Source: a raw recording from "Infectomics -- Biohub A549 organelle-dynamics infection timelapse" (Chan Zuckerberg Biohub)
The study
Live A549 human lung adenocarcinoma cells carrying fluorescent reporters are filmed over time on Mantis, a correlative label-free and light-sheet microscope, under three conditions: uninfected, dengue virus (MOI 5) and Zika virus (MOI 5), with 81 fields per condition, each condition in one well.

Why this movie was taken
It is one of the Zika fields (well B4) in a collection made to record cell and organelle dynamics during infection; nobody chose it for what it shows, and it may be uneventful. Left panel: fluorescence, green = CAAX-mScarlet (plasma membrane), magenta = H2B-IFP (nucleus). Right panel: label-free phase of the same field, one plane. No channel reports which cells are infected. 11 frames, 120 min apart, from 5 h to 25 h after infection (taking the archive's 'hours post perturbation' as the first frame); 0.260 µm per pixel. Fluorescence is a projection that may not span the cells' whole depth, shown at fixed contrast with gamma 0.7; the brightest parts can saturate. Bleaching, drift and focus are uncorrected. Fields of one well can overlap, so they are not independent replicates.

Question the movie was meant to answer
What, if anything, changes in the shape, membrane, nuclei and number of cells between 5 and 25 h after Zika virus is added, and how does this compare with uninfected and dengue wells?

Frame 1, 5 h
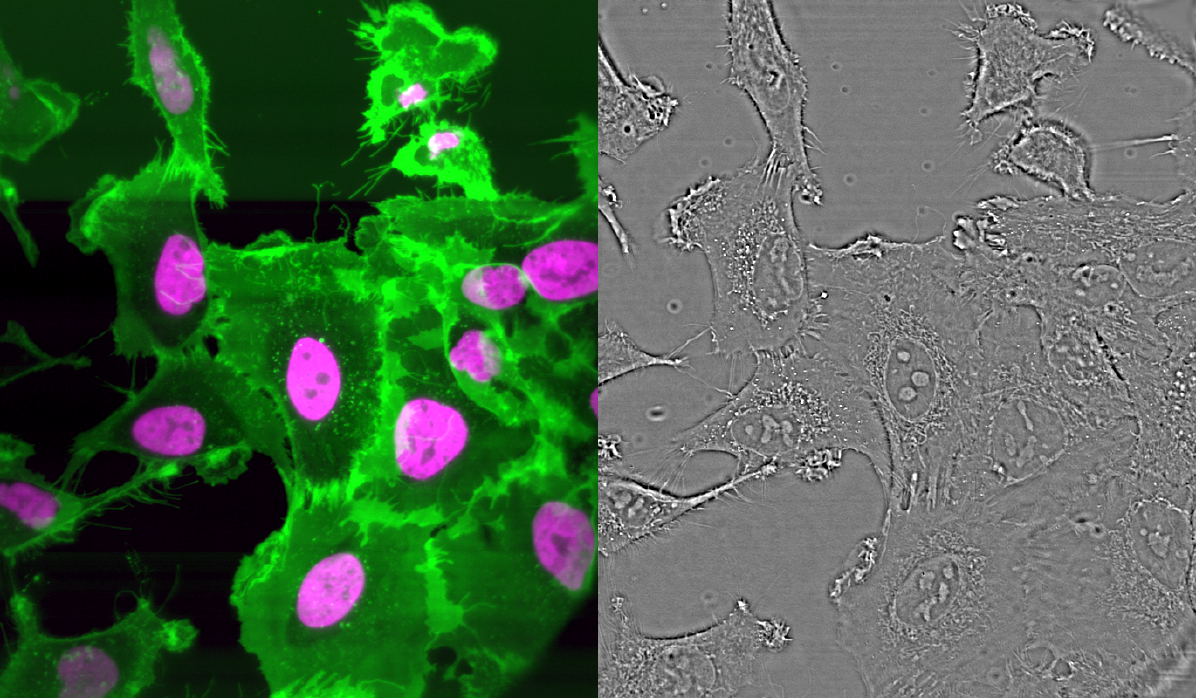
These are A549 cells, a lung epithelial cancer line that spreads into flat, loosely joined sheets while individual cells crawl and divide. Prenylated CAAX-mScarlet anchors in the plasma membrane and reports edges, protrusions and some internal vesicles, while H2B-IFP follows chromatin. In other work, Zika virus enters by endocytosis and replicates on remodelled ER membranes, with most new virus appearing after roughly half a day. The movie therefore probably starts before any major cell damage, and tests whether shape, nuclei or cell number change later. Neither marker shows who is infected.

At 5 h the sheet looks healthy. Most cells are well spread, with ruffled free edges, fine filopodia or retraction fibres, and CAAX-rich bands where neighbours meet or overlap. The central cell carries CAAX puncta around its nucleus, probably endosomes or Golgi-derived vesicles. Large, smooth interphase nuclei exclude H2B from their nucleoli, which phase shows as distinct bodies.

Two neighbouring small cells above the sheet differ: their chromatin is compact and lobed, their membrane signal intense, and long fibres trail from their edges. They are probably daughters respreading after mitosis, though stress or early death could also compact chromatin. Whether their nuclei expand will help decide.

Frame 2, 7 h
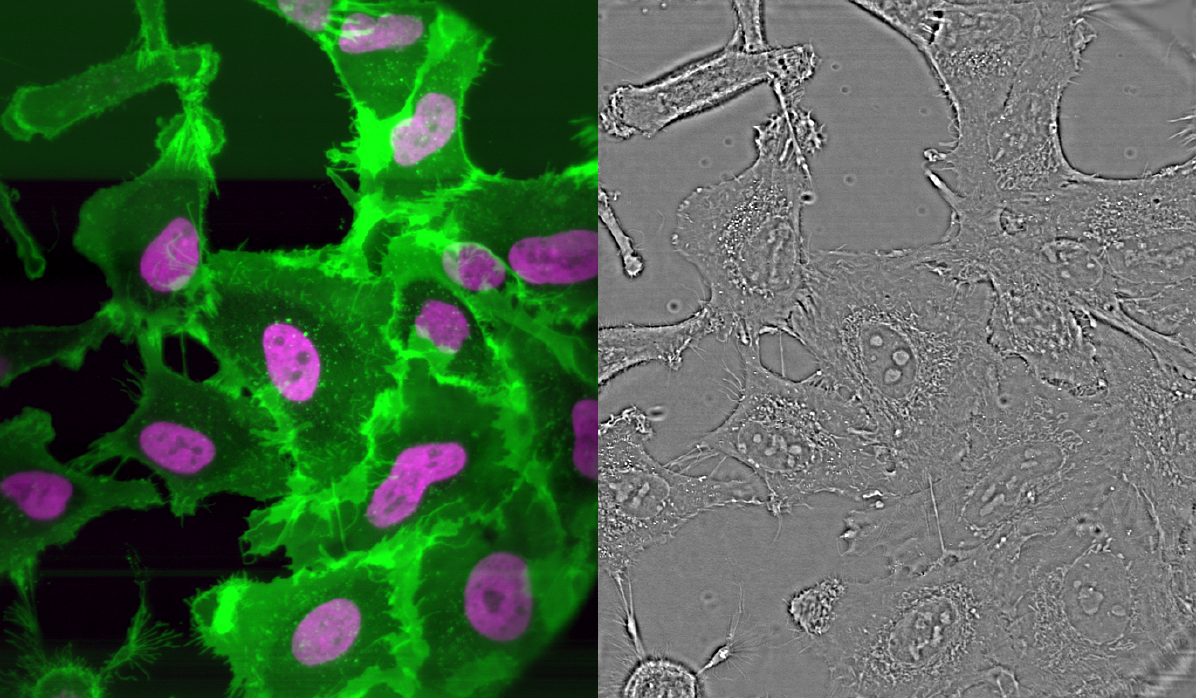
The sheet is rearranging by crawling, and the two small cells above it seem to be recovering from division. In their place are two well-spread cells with large, smooth nuclei, joined to the sheet. If these are the same cells, which a two-hour gap cannot prove, the expanded chromatin favours daughters re-entering interphase over early death.

Right of centre, one cell has pushed a ruffled lamella into the gap opening between the central cell and the cell below, which have moved apart. Its nucleus has gone from rounded to long, bent and waisted along the same axis. Actomyosin pulling and squeezing by neighbours probably deform it; two overlapping nuclei are less likely, since phase shows one continuous outline.

At the lower left, a spread cell has apparently rounded up, leaving branched retraction fibres on the substrate. This could be mitotic entry or detachment; the frame edge hides its chromatin. Nothing here yet points specifically to Zika.

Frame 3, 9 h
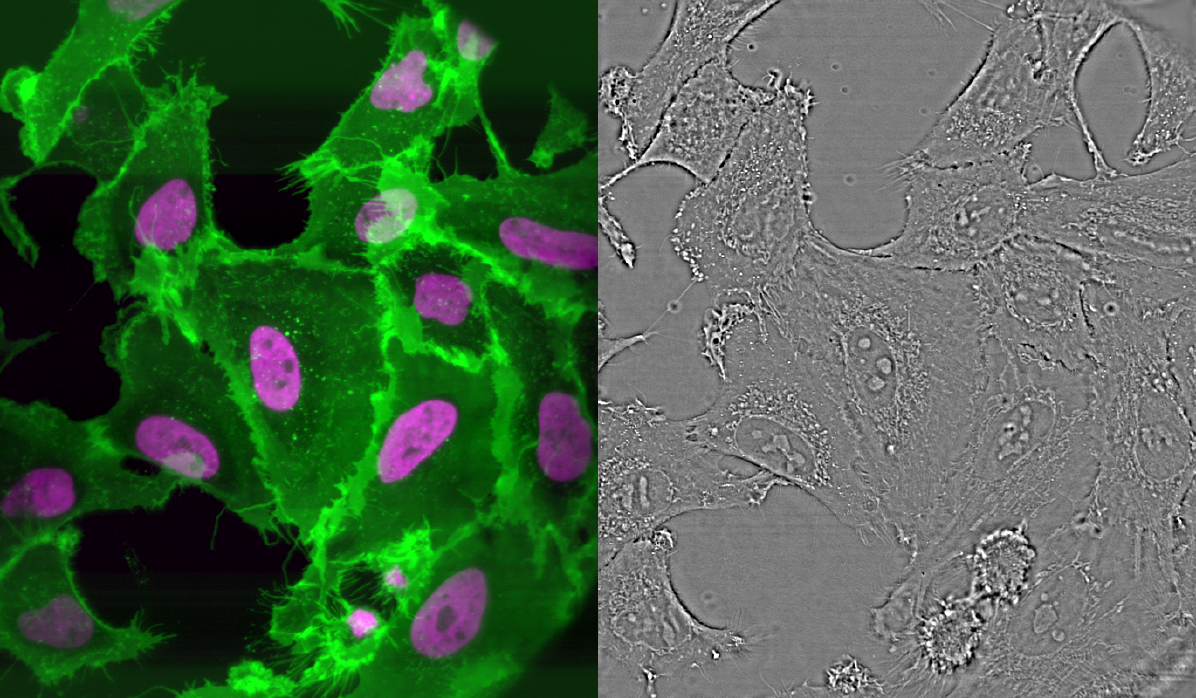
The sheet is still proliferating: the cell at the bottom has probably just divided. Its spread body and large oval nucleus are gone. In their place sit two rounded, rough-surfaced cells of similar size, each with one small, dense H2B mass, among CAAX-rich fibres. The matched pair suggests daughters after chromosome segregation, with surface blebbing as in many late divisions. Apoptotic fragmentation could look similar, so the next frame should show either respreading with nuclear expansion or further shrinkage.

The waisted nucleus right of centre is now a smooth oval, so its deformation was reversible, consistent with squeezing and release during crawling. At the lower left, where the rounded cell was, a spread cell holds an interphase nucleus; if it is that cell or a daughter, lethal detachment becomes unlikely. Left of centre, a neighbour's ruffled lamella has advanced along the central cell and closed the small gap between them.

No Zika-specific damage is evident at 9 h.

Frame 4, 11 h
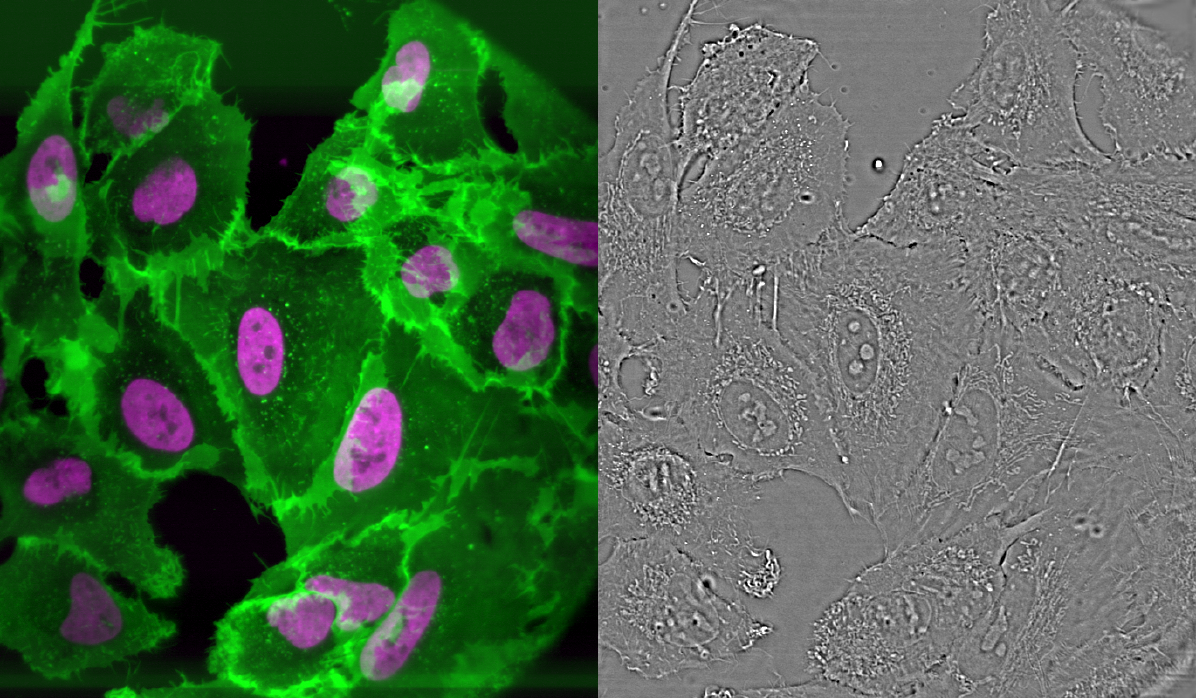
The bottom pair has completed division. Where two rounded, blebbed cells held dense H2B masses at 9 h, two low, spread cells now carry much larger interphase nuclei. Decondensing chromatin and re-forming adhesions fit early G1 and make the apoptotic alternative unlikely. Their nuclei are still irregular and lie close together, with a CAAX-rich fold or contact beside them. The adjacent nucleus, oval before, is now long and narrow, probably squeezed as the daughters flattened against that cell.

The sheet is also closing its gaps by spreading and crawling. To the left, cells now cover most of the former open space, leaving small holes, and a cell with a clear nucleus has appeared at the upper left. Sharp-edged CAAX patches over several nuclei suggest that neighbours' lamellae are overlapping them rather than stopping at contact.

The central cell keeps its smooth nucleus and perinuclear puncta. Even at 11 h, growth and motility continue without evident Zika-specific damage, though infection of these cells remains unknown.

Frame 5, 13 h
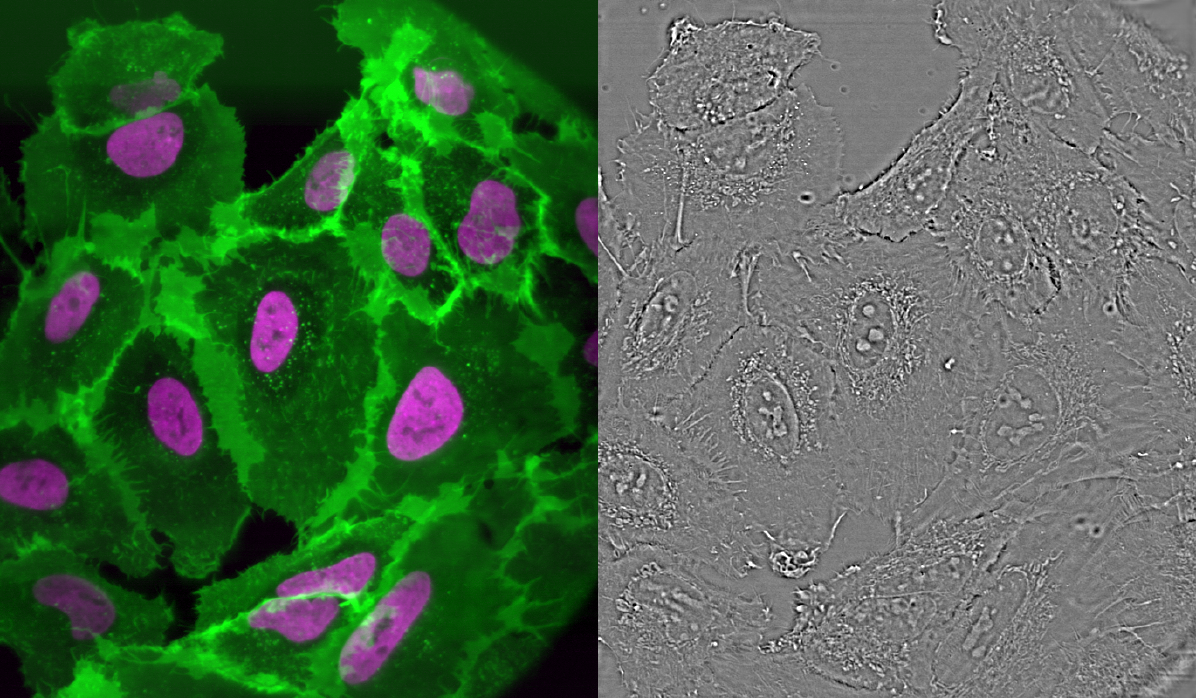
The sheet keeps closing by crawling and overlapping rather than by adding cells. The cell left of the centre has sent a broad lamella down into the large gap below it, reducing the gap to a small opening, and phase shows ruffled membrane at its tip. Its border with the central cell has become a wide, serrated CAAX-rich band, probably two lamellae stacked together. A cell with an oval nucleus now fills the area to its upper left; it may be the elongated cell formerly higher at the left edge, but two hours is too long to be sure.

Right of centre, the lamella has withdrawn from the nucleus, which has become broad and rounded, so its deformation again tracks neighbour contacts. The bottom daughters' nuclei are smoother and lie side by side, with a CAAX-rich border between them, supporting continued G1 respreading.

The central cell's nucleus has begun to narrow: its area falls from about 250 to 215 µm², with a matching outline in phase, although it stays a smooth oval in a broadly spread cell. Its puncta remain concentrated near the nucleus, much as at 11 h, so vesicle positioning has not visibly changed. No rounding or chromatin fragmentation is evident.

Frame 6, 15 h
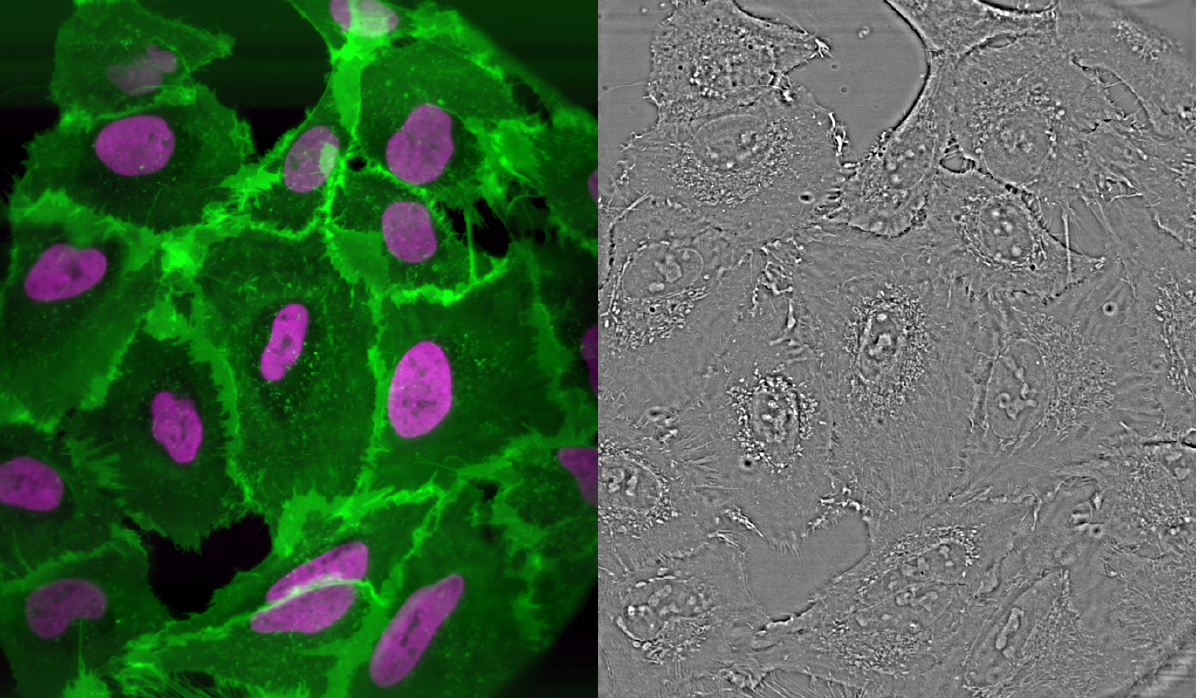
The left-of-centre cell is pulling back, and its nucleus is changing shape. Its lower lamella has withdrawn so that the gap below reopens, its broad overlap with the central cell has thinned to a serrated border, and its smooth oval nucleus is now smaller and crumpled. Phase shows coarser, more contrasting granules packed around it. The central cell's nucleus is also narrower and waisted, although that cell remains well spread, so simple squeezing by neighbours is less convincing here than in the earlier reversible case.

In other work, Zika replication vesicles gather on one side of the nucleus in A549 cells, and a microtubule cage surrounds both (PMC13288479). Such a mass or cage might indent the nucleus, but contractility or ordinary stress could do the same, and no marker identifies infection.

At the upper right, a cell has probably crawled up and leftward: its bilobed nucleus is now broad, and a taut CAAX-rich fibre crosses the new holes behind it. No division or chromatin fragmentation is visible.

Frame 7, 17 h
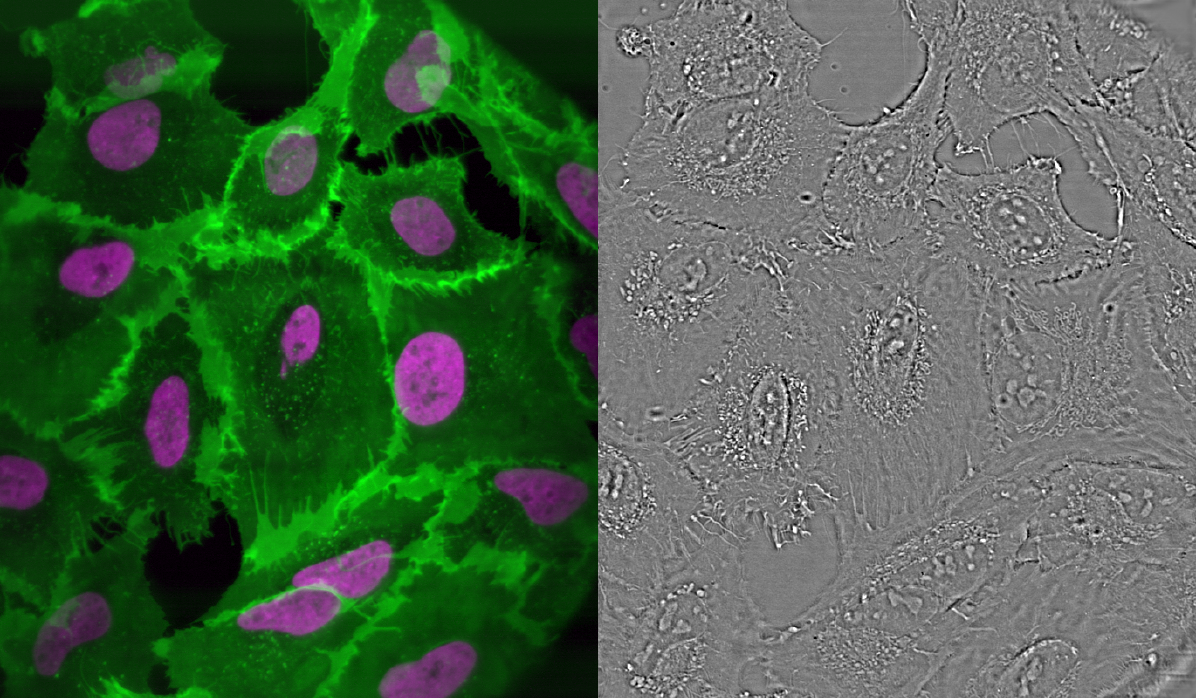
The central cell's nucleus is deforming further while the cell itself stays attached and broadly spread. Since 15 h its waisted nucleus has become a smaller oval with a thin H2B-positive tail at its lower end. Beside and below it lies a CAAX-poor zone ringed by puncta, and phase shows granules crowding there. A perinuclear organelle mass or cytoskeletal cage may be pressing on the nucleus and drawing out a chromatin-filled protrusion. That would fit a Zika replication factory, but mechanical strain or a micronucleus-like defect could look similar. The chromatin has not fragmented.

The left-of-centre nucleus has smoothed into a long oval, so its crumpling was at least partly reversible, although coarse granules still surround it.

Above, the sheet is pulling apart: the upper-right cell has moved away from the small cell below it, leaving filopodia or retraction fibres across an enlarged gap. This looks like loss of contact through crawling rather than cell death.

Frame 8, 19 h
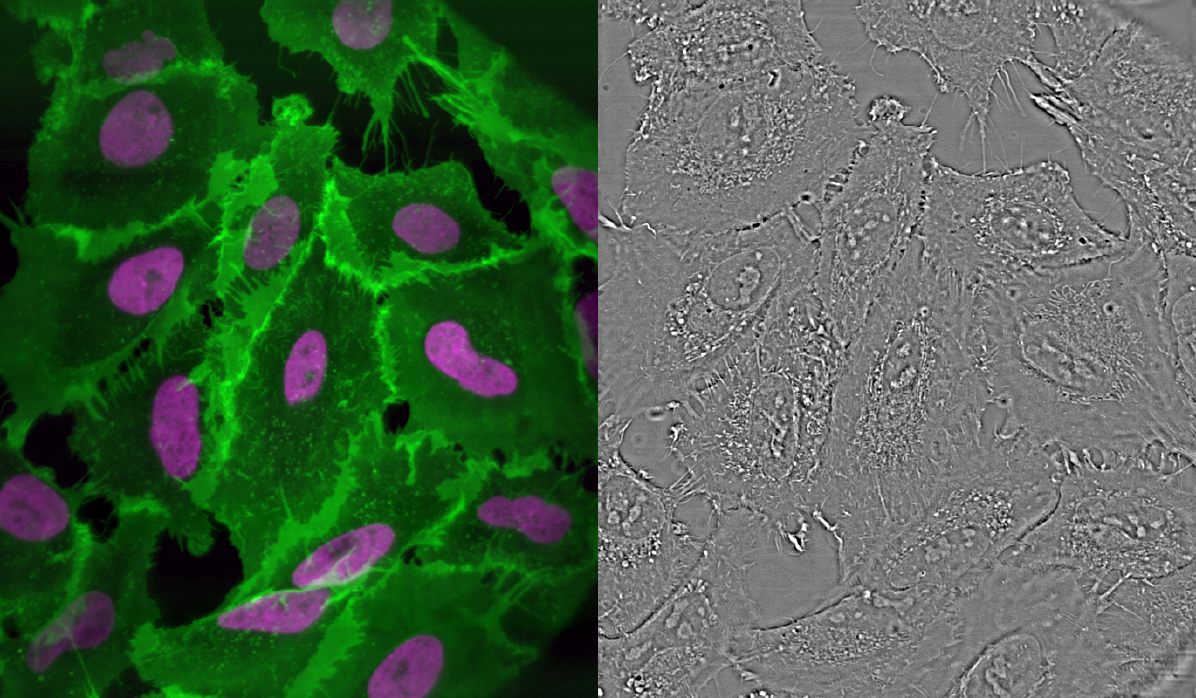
The central cell's nucleus is recovering its shape. The H2B-positive tail is gone, leaving a smooth oval with a blunt lower end, and the puncta and phase granules below it are less tightly gathered around a CAAX-poor zone. This makes the micronucleus-like defect I raised at 17 h less likely and favours transient strain, although a Zika factory is not excluded. The left-of-centre nucleus is also fuller, so its earlier crumpling has largely reversed.

Crawling continues to remodel the sheet. The upper-right cell has probably retreated upward, trailing long retraction fibres across a wider gap. The small cell that adjoined it has slid down between its neighbours, wedging the central cell into a narrower shape. A ruffled CAAX-rich knob at its upper tip may be membrane recoiling after contact broke, or blebbing.

Right of centre, the broad nucleus is again long, bent and waisted, as at 7 h, so this deformation recurs. No mitosis, chromatin fragmentation or clear cell loss is visible.

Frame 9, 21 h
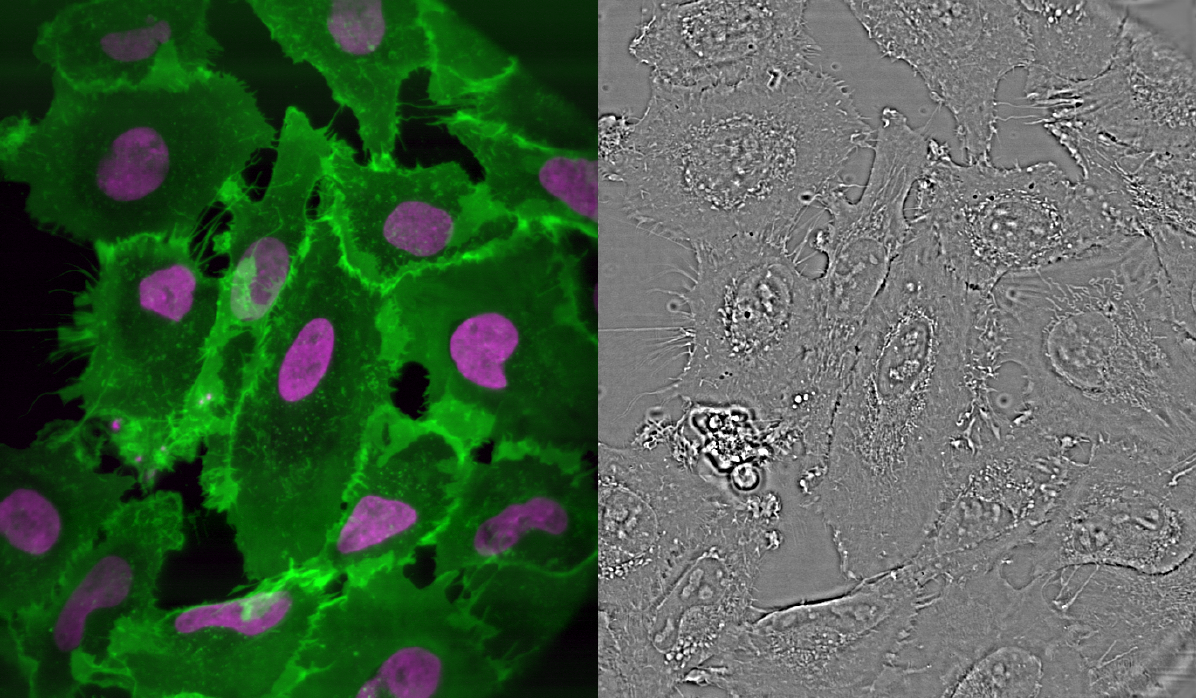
A cell to the left of the central cell has probably died by apoptosis, the first clear death in this field. Its long oval nucleus and spread body are gone; nearby lies a refractile, blebbed mass with CAAX-rich membrane and a few small, bright H2B specks. Scattered fragments argue against mitosis, though debris drifting in after the cell left is possible. This is probably the cell whose nucleus crumpled at 15 h, so its later smoothing did not mean lasting recovery. In other work at a lower dose, Zika-infected A549 cells died mainly at 48–72 h, with no visible death at 24 h (PMC8265652), so one death at 21 h without an infection marker could well be background.

The cell above it has retracted, trailing fibres over newly bare substrate, and its nucleus is smaller and angular; lost tension or early stress could explain this. The central nucleus is a larger, smooth oval, further supporting reversible strain. The bottom daughters have moved apart, and the upper-right cell has regained contact with its lower neighbour.

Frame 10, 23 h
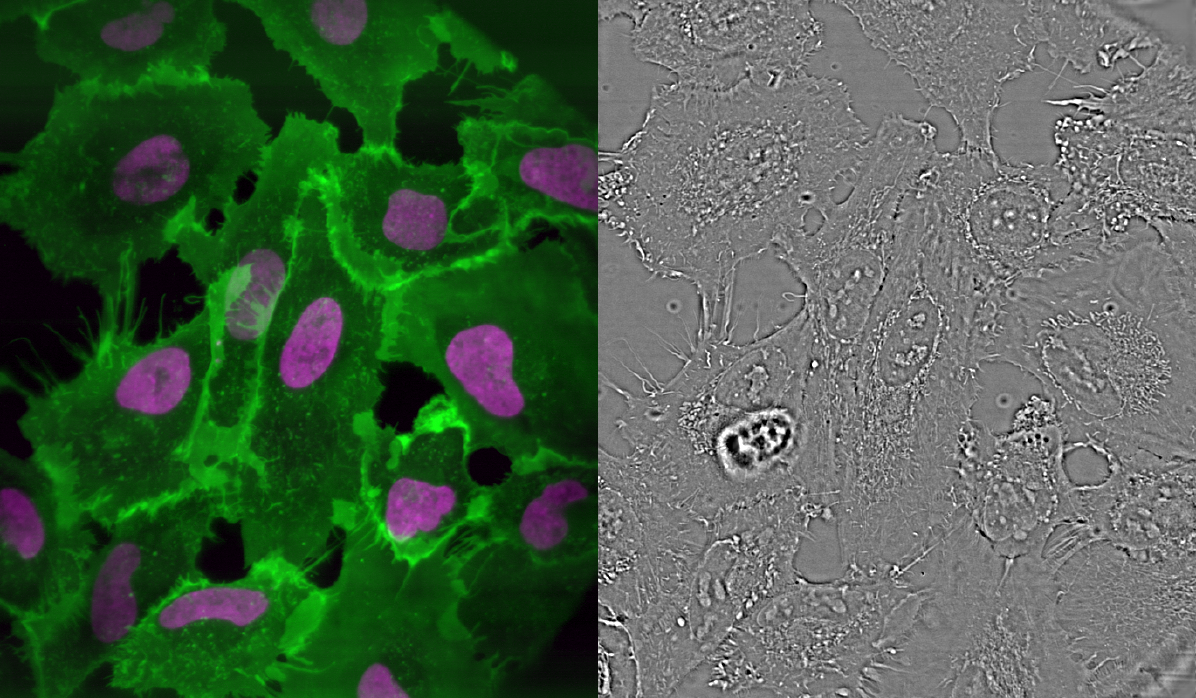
The surviving cells are closing the wound left by the death. The cell above the remains, which I suspected of early stress, has probably crawled down over the site: its nucleus has shifted about 24 µm the same way and become a full, smooth oval, with long retraction fibres trailing behind. That favours motility and altered tension over decline. The central cell has also spread, reducing the gap below to small holes.

The scattered corpse is gone. Phase now shows one compact, refractile body within that crawling cell's outline, without a matching CAAX or H2B signal, and the cell's own membrane signal continues beneath it. The remains have probably gathered into a body lying on the cell, above the fluorescence depth; engulfment is possible but less supported. Two faint H2B specks persist along the crawling cell's border.

Below and right of centre, one of the two daughters of the 9 h division has contracted. Its nucleus is lobed, and its upper edge carries a CAAX-rich, blebbed mass with dark vesicles in phase. This could be early death or strong contraction; its chromatin has not fragmented, and its infection status is unknown.

